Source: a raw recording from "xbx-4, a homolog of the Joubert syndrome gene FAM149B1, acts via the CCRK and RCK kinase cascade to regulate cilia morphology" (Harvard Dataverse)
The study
The authors film GFP-tagged XBX-4, the worm homolog of the Joubert syndrome protein FAM149B1, in sensory cilia of live wild-type and dyf-18 mutant C. elegans. DYF-18 is the worm's CCRK kinase. The deposit holds movies of amphid, phasmid and AWA cilia, with kymographs and particle velocities.

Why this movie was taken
It is one of many recordings made to look for XBX-4 particle movement in cilia and compare genotypes. All recordings were deposited, including those filed as not moving or discarded; which group this one belongs to is not stated. It shows the head of a dyf-18 mutant, imaged at the amphid cilia. Grey is GFP::XBX-4, expressed from the xbx-4 promoter (promoter and tag order inferred from the file name); dendrites and autofluorescence may also appear. Single focal plane, one channel (488 nm), 199 frames about 0.301 s apart, 0 to 59.6 s; 512 x 512 px, 0.133 µm per pixel. No stimulus is recorded; age, immobilisation and orientation are unknown. Contrast is fixed with gamma 0.5, so bright spots may clip. There is no bleach, drift or focus correction.

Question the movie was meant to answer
In a dyf-18 mutant, where is GFP::XBX-4 in the amphid cilia, and does any of it move along them during the recording?

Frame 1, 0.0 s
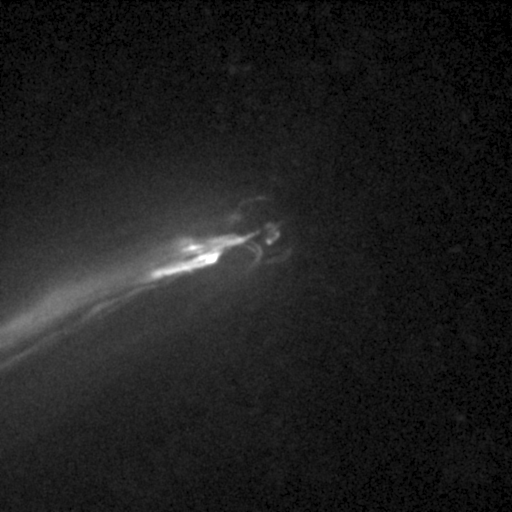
The amphids are paired sense organs in the worm's head. In each, neurons send dendrites to the nose, where bundled cilia sample chemicals through a pore. Each channel cilium has a transition zone, a middle segment of doublet microtubules and a distal segment of singlets. In wild type, kinesin-II and OSM-3 together carry intraflagellar transport (IFT) trains along the middle segment at about 0.7 µm/s, OSM-3 continues alone at about 1.2 µm/s, and dynein returns them. DYF-18/CCRK and the related kinase DYF-5 are known to restrain cilium length and regulate these motors. The movie tests where GFP::XBX-4 sits without DYF-18, and whether it travels; IFT-speed particles would advance about 0.2-0.4 µm per frame.

At the start, GFP::XBX-4 is concentrated in elongated, overlapping streaks at the dendrite ends, probably the ciliary bundle, so the protein still reaches this region without the kinase. The brightest patches may be ciliary bases or overlapping, possibly clipped signal; without a transition-zone marker I cannot assign segments. A fainter thin process and a diffuse band run back toward the cell bodies, consistent with dendrites. The dim arcs and small ring nearer the nose could be curled cilia, other sensory endings or cuticle autofluorescence. One frame cannot show transport.

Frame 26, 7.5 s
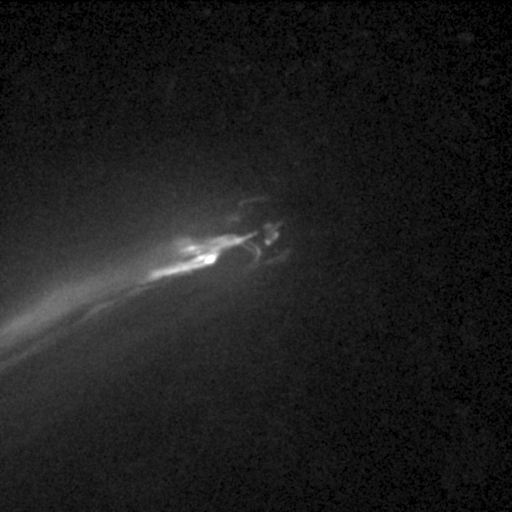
Most of the GFP::XBX-4 stays in place over these 7.5 s, but a faint part of it moves toward the nose. The same streaks, bright patch and thin process toward the nose persist, so the dyf-18 mutant holds a large, standing pool of the protein around its ciliary endings. That pool could be bound at ciliary bases or axonemes, or be a steady state in which molecules exchange without changing the pattern.

Within the bundle ahead of the patch, weak brightenings advance noseward between about 1.5 and 5.7 s, at roughly 0.6-0.8 µm/s. That direction and speed fit kinesin-driven IFT carrying some XBX-4, although these features are only slightly brighter than the pool they cross. I see no matching movement back toward the dendrites and none along the long streak.

The brightest patch goes from angular to rounder, but it is clipped early on, so its outline is a poor guide to how much XBX-4 it holds. The endings shift back together by only about 0.1 µm, which fits slight head movement. I would not read the rounder patch as accumulation.

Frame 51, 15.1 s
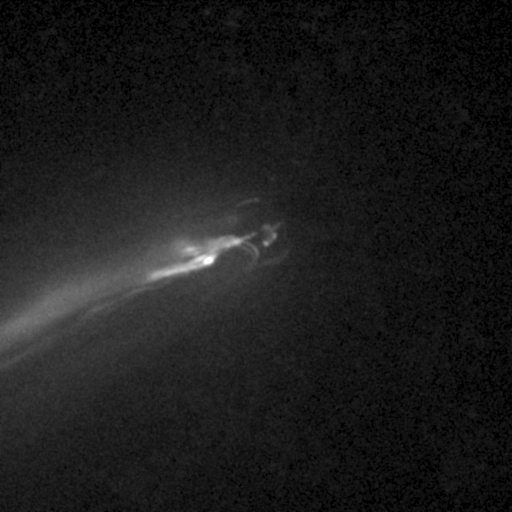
The dyf-18 endings keep most of their GFP::XBX-4 in the same place while a small fraction travels noseward through the bundle. Between about 13 and 15 s a faint brightening runs some 2.6 µm along the bundle toward the curved lines at about 1 µm/s, and the weaker fluctuations around it also drift noseward. The speed and one-way direction fit anterograde IFT, so kinesin-driven delivery of XBX-4 probably continues without DYF-18. The long streak and its patch show no such movement, so their protein is bound, exchanging in place, or too bright to reveal dim trains.

The two fine curved lines leaving the bundle keep their bend and spacing. That makes them look like real, fixed structures, possibly two bent cilia or the edges of one swollen ending; a GFP-filled membrane cannot be told from axonemes here.

The outer arc loses its hooked rear part, while the patch and ring shift together by nearly 0.3 µm. Slow tilt or focus change explains this better than a cilium shortening within seconds. The streak has dimmed by about a fifth in this interval, from bleaching, defocus or both.

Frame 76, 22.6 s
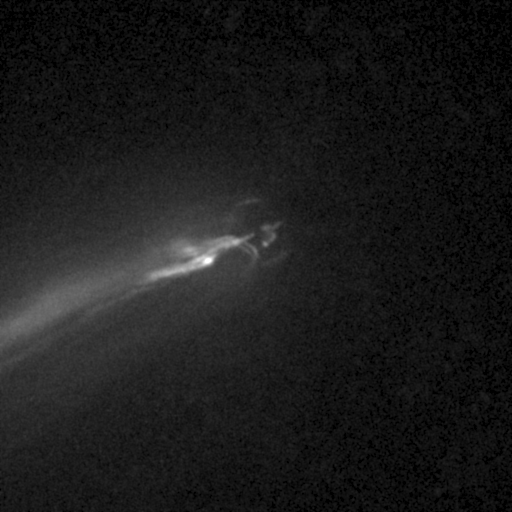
XBX-4 is still moving noseward through the bundle in the dyf-18 mutant, and this interval holds the clearest passage. From about 18.4 to 20.9 s a brightening travels along the bundle to the root of the curved lines at about 1 µm/s, within the speed range of kinesin-driven IFT. Nothing comparable returns toward the dendrites, though dim dynein-driven return could be missed.

Most GFP::XBX-4 nevertheless stays where it was. The long streak, its bright patch and the neighbouring bundle keep their outlines while dimming. The patch on the streak and the spot at the rear of the hooked ending hold their positions, so the two brightest concentrations are a standing pool and the moving fraction is small beside them.

The patch looks smaller and the thin process running back toward the cell bodies blurs, while the short process pointing noseward stays crisp. Uneven changes like these fit a slow tilt or focus change, with some bleaching, better than XBX-4 leaving one compartment. The small ring near the nose now reads as an open, hooked line, so it may be a curved or overlapping ending cut by the focal plane; its identity is still unknown.

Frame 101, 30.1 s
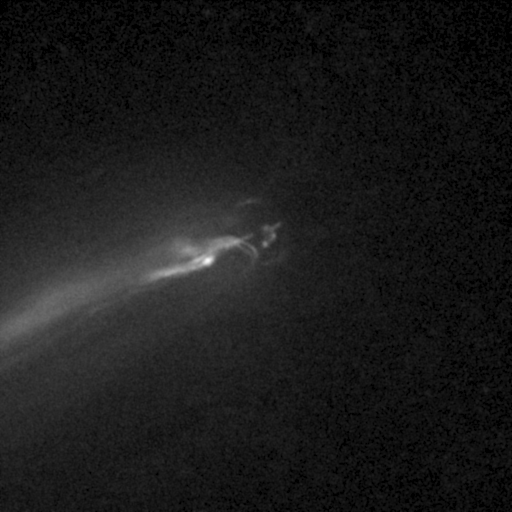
The dyf-18 endings still hold GFP::XBX-4 in the same arrangement at 30.1 s, halfway through the recording. The patch on the long streak and the spot on the hooked ending near the nose hold their positions, so these are stationary concentrations, such as bound protein, local swellings or overlapping membrane, rather than cargo in transit.

The hooked ending now looks more beaded, but its beads sit along the same curve and none advances. The short noseward process, crisp at 22.6 s, is fainter, and the thin process toward the cell bodies is blurrier, while the paired curved lines persist. Such uneven fading without a shift in the pool again favours slow defocus, perhaps with bleaching, over XBX-4 being exported or a cilium retracting.

The noseward movement seen in the bundle earlier does not stand out in this interval. Transport may have paused or become too dim, but the bundle is also poorly focused now, which would hide weak trains.

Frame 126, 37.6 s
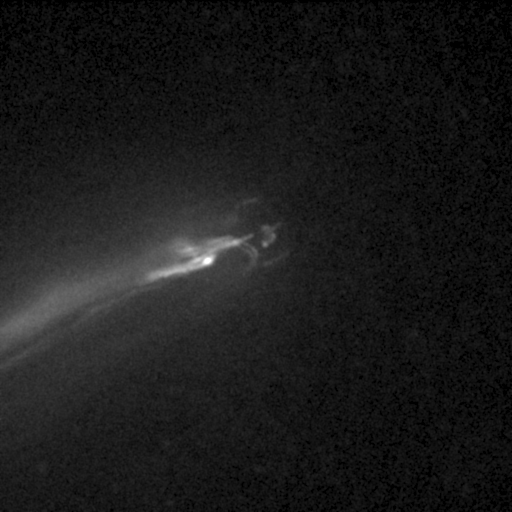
The dyf-18 endings still hold their GFP::XBX-4 in place, and structures that seemed to be fading come back almost at once. Between 30.7 and 31.3 s the streak, its patch and the bundle beside it brighten by roughly a third, the streak's outline sharpens, and the thin process toward the cell bodies is again a distinct line. Exported XBX-4 would not return to so many separate places within 0.6 s, and a retracted cilium would not regrow this fast. The endings had therefore stayed intact and had only slipped out of focus.

The bundle and streak move sideways by less than 0.05 µm during this step, after half a minute of gradual fading, and fading then resumes. A single axial refocus fits that course better than a muscle twitch, though the cause is not recorded. The brighter patch is thus restored focus, not accumulation, and dimming that the refocus did not restore is probably mostly bleaching.

At the root of the curved lines, weak fluctuations again drift noseward at IFT-like speed, but I find no clear passage through the bundle itself here. Any delivery in these seconds is small beside the standing pool.

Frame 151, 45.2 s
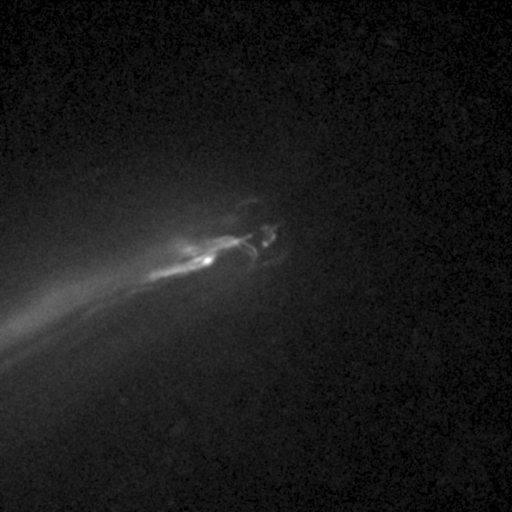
XBX-4 again moves noseward in the dyf-18 mutant, now most visibly where the bundle passes into the paired curved lines. Between about 42.4 and 46 s a faint brightening follows this bend at roughly 0.7 µm/s, close to the speed of middle-segment IFT. Because it keeps to the curve, at least one of these lines is probably a cilium with microtubule tracks, rather than merely the edge of a swollen membrane.

The standing pool remains in position, with the patch on the long streak and the spot on the hooked ending unmoved. In wild type an amphid channel cilium is roughly 7 µm long, so a train at known IFT speeds would cross it in about 6-10 s. The recording now spans several such crossings, yet the pattern does not change. Delivery must be small or balanced by return, although the streak has lost about half its starting brightness and slow loss cannot be separated from bleaching and defocus.

The paired lines appear shorter because their far ends have faded, while the outer arc reads as a smoother bend. The far ends also dim and return within this interval, so these are probably bent endings shifting through focus, not tips shortening.

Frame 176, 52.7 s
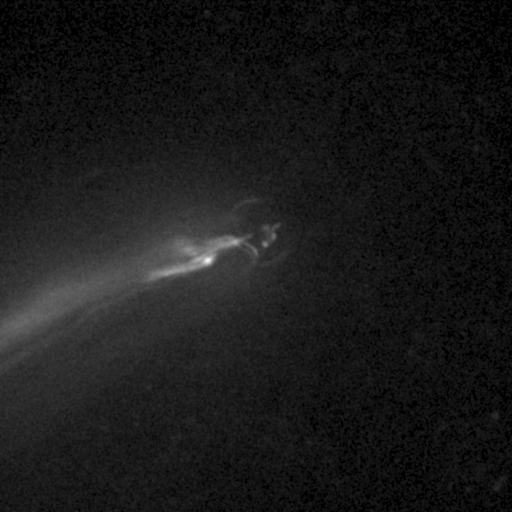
The dyf-18 endings keep their GFP::XBX-4 pool where it was, with the patch on the long streak and the rear spot of the hooked ending unmoved. The pool goes on dimming gradually, as expected from bleaching and defocus, so small delivery or loss cannot be read from brightness.

The hooked ending is again broken into several spots, as at 30.1 s, and they lie along its old curve. Recurrence without advance suggests fixed swellings, bends or crossings of a ciliary ending, seen best at certain focal depths, rather than moving trains. The outer arc becomes crisper while the thin process toward the cell bodies blurs, which fits slight head tilt or focus change.

The paired curved lines now read mostly as one line because the inner one has faded while the outer stays bright. The inner line remains as a faint shoulder in its old place, so the two have not merged; it has probably slipped out of focus. I find no convincing noseward passage of XBX-4 in this interval, so the movement seen earlier is intermittent or falls below what can be detected here.

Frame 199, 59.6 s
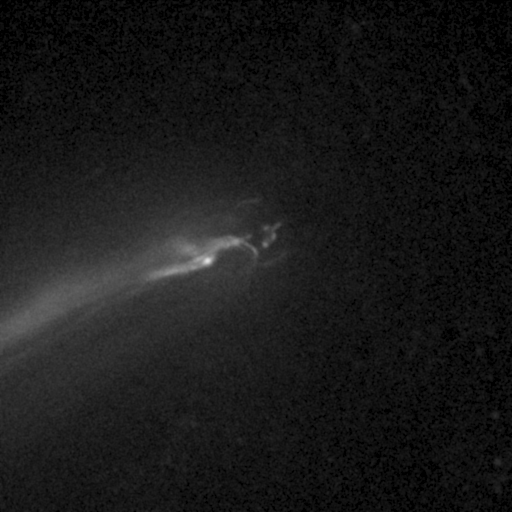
The dyf-18 endings finish the minute with their GFP::XBX-4 pool in the same places but much dimmer. The middle of the long streak has lost about 60% of its starting signal and the whole field about a third. Bleaching and defocus probably explain most of this, but they could hide a modest loss of XBX-4. Over the last 7 s the patch and the spots on the hooked ending keep their positions, which strengthens the case for fixed swellings, bends or bound protein.

The curved line leaving the bundle now reads as one continuous arc because the inner line has become very faint, while the outer arc and the thin process toward the cell bodies are fainter too. Since such features have faded and returned before, focus remains likelier than retraction or export.

A weak noseward brightening may cross the bundle at about 54.5-56.6 s. With the clearer passages near 13-15 and 18-21 s, it suggests that XBX-4 not only reaches the amphid endings without DYF-18 but that a small part of it travels toward the cilium tips at IFT-like speed. Most of what is visible remains a stationary pool, and whether the kinase alters this balance needs wild-type recordings.

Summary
Amphid neurons send dendrites to the nose. In wild type, IFT motors build and supply their cilia, and DYF-18/CCRK, acting through DYF-5, restrains cilium length (PMC9391949). In this dyf-18 mutant, GFP::XBX-4 was concentrated from 0.0 s in streaks at the presumed ciliary bundle, with weaker signal in bent noseward endings and processes probably representing dendrites. That arrangement lasted to 59.6 s, after a common backward drift of about 0.5 µm, mostly before 20 s. Against this standing pool, faint brightenings moved noseward through the bundle into the curved lines, most clearly at 13-15 and 18-21 s, at about 0.7-1 µm/s. The patch on the long streak and the beads on the hooked ending did not advance. The endings faded slowly, then regained brightness and sharpness within 0.6 s at about 31 s with almost no sideways movement, so they had lost focus rather than retracted; a refocus is likely. By the end the mid-streak signal was down about 60%. Bleaching and defocus are likely reasons, but modest XBX-4 loss cannot be excluded. A stable pattern does not distinguish bound protein from balanced exchange.

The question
Without DYF-18, GFP::XBX-4 still reaches the amphid endings: the 0.0 s frame shows it in the streaks, fainter bent endings and probable dendrites. Base, middle and distal segments cannot be assigned without markers. Most of it is stationary, but a small fraction does move. Across the recording, fluctuations in the bundle and the root of the curved lines shift noseward by about 0.4, 0.7 and 0.8 µm after 0.6, 0.9 and 1.2 s, which fits anterograde IFT; tissue beside the endings shows no such shift. Individual passages are faint, and only those at 13-15 and 18-21 s are convincing alone; weaker ones occur near 2-6, 42-46 and 55 s. I found no clear return movement. Along the rear and middle of the long streak, a train more than about 5% brighter than its surroundings should have been visible, and none was; in the bundle the limit is nearer 10%. One mutant recording cannot show whether losing DYF-18 alters transport.

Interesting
1. The long streak spans roughly 8 µm, with its brightest patch near the noseward end. XBX-4 moves in the bundle ahead of the patch but not detectably along the streak, which favours dendrite endings or ciliary bases for streak and patch, with cilia beginning near it. A tip-side accumulation or overlap remains possible. Confidence in the patch's persistence is high; in its identity, low. Transition-zone and axoneme markers would decide, and photobleaching only the patch would test exchange.

2. Paired curved lines bend away from the bundle and look like one arc by 59.6 s because the inner line fades in place. Noseward movement follows their bend, so at least one is probably a cilium, perhaps misrouted or overlong. A second dyf-18 recording also has curled noseward endings, but a wild-type one has arched endings too. Confidence in the bend is high, in a mutant defect low. Membrane and tubulin markers in z-stacks, compared with wild type and a dyf-18 rescue, would test this.

3. The hooked ending repeatedly shows beads at fixed positions. They could be varicosities, stalled XBX-4 or crossings seen in focus. Confidence that they are stationary is high, since they stay within about one pixel (0.13 µm) once drift is removed. Fast volumetric imaging with membrane and IFT markers would separate these possibilities.

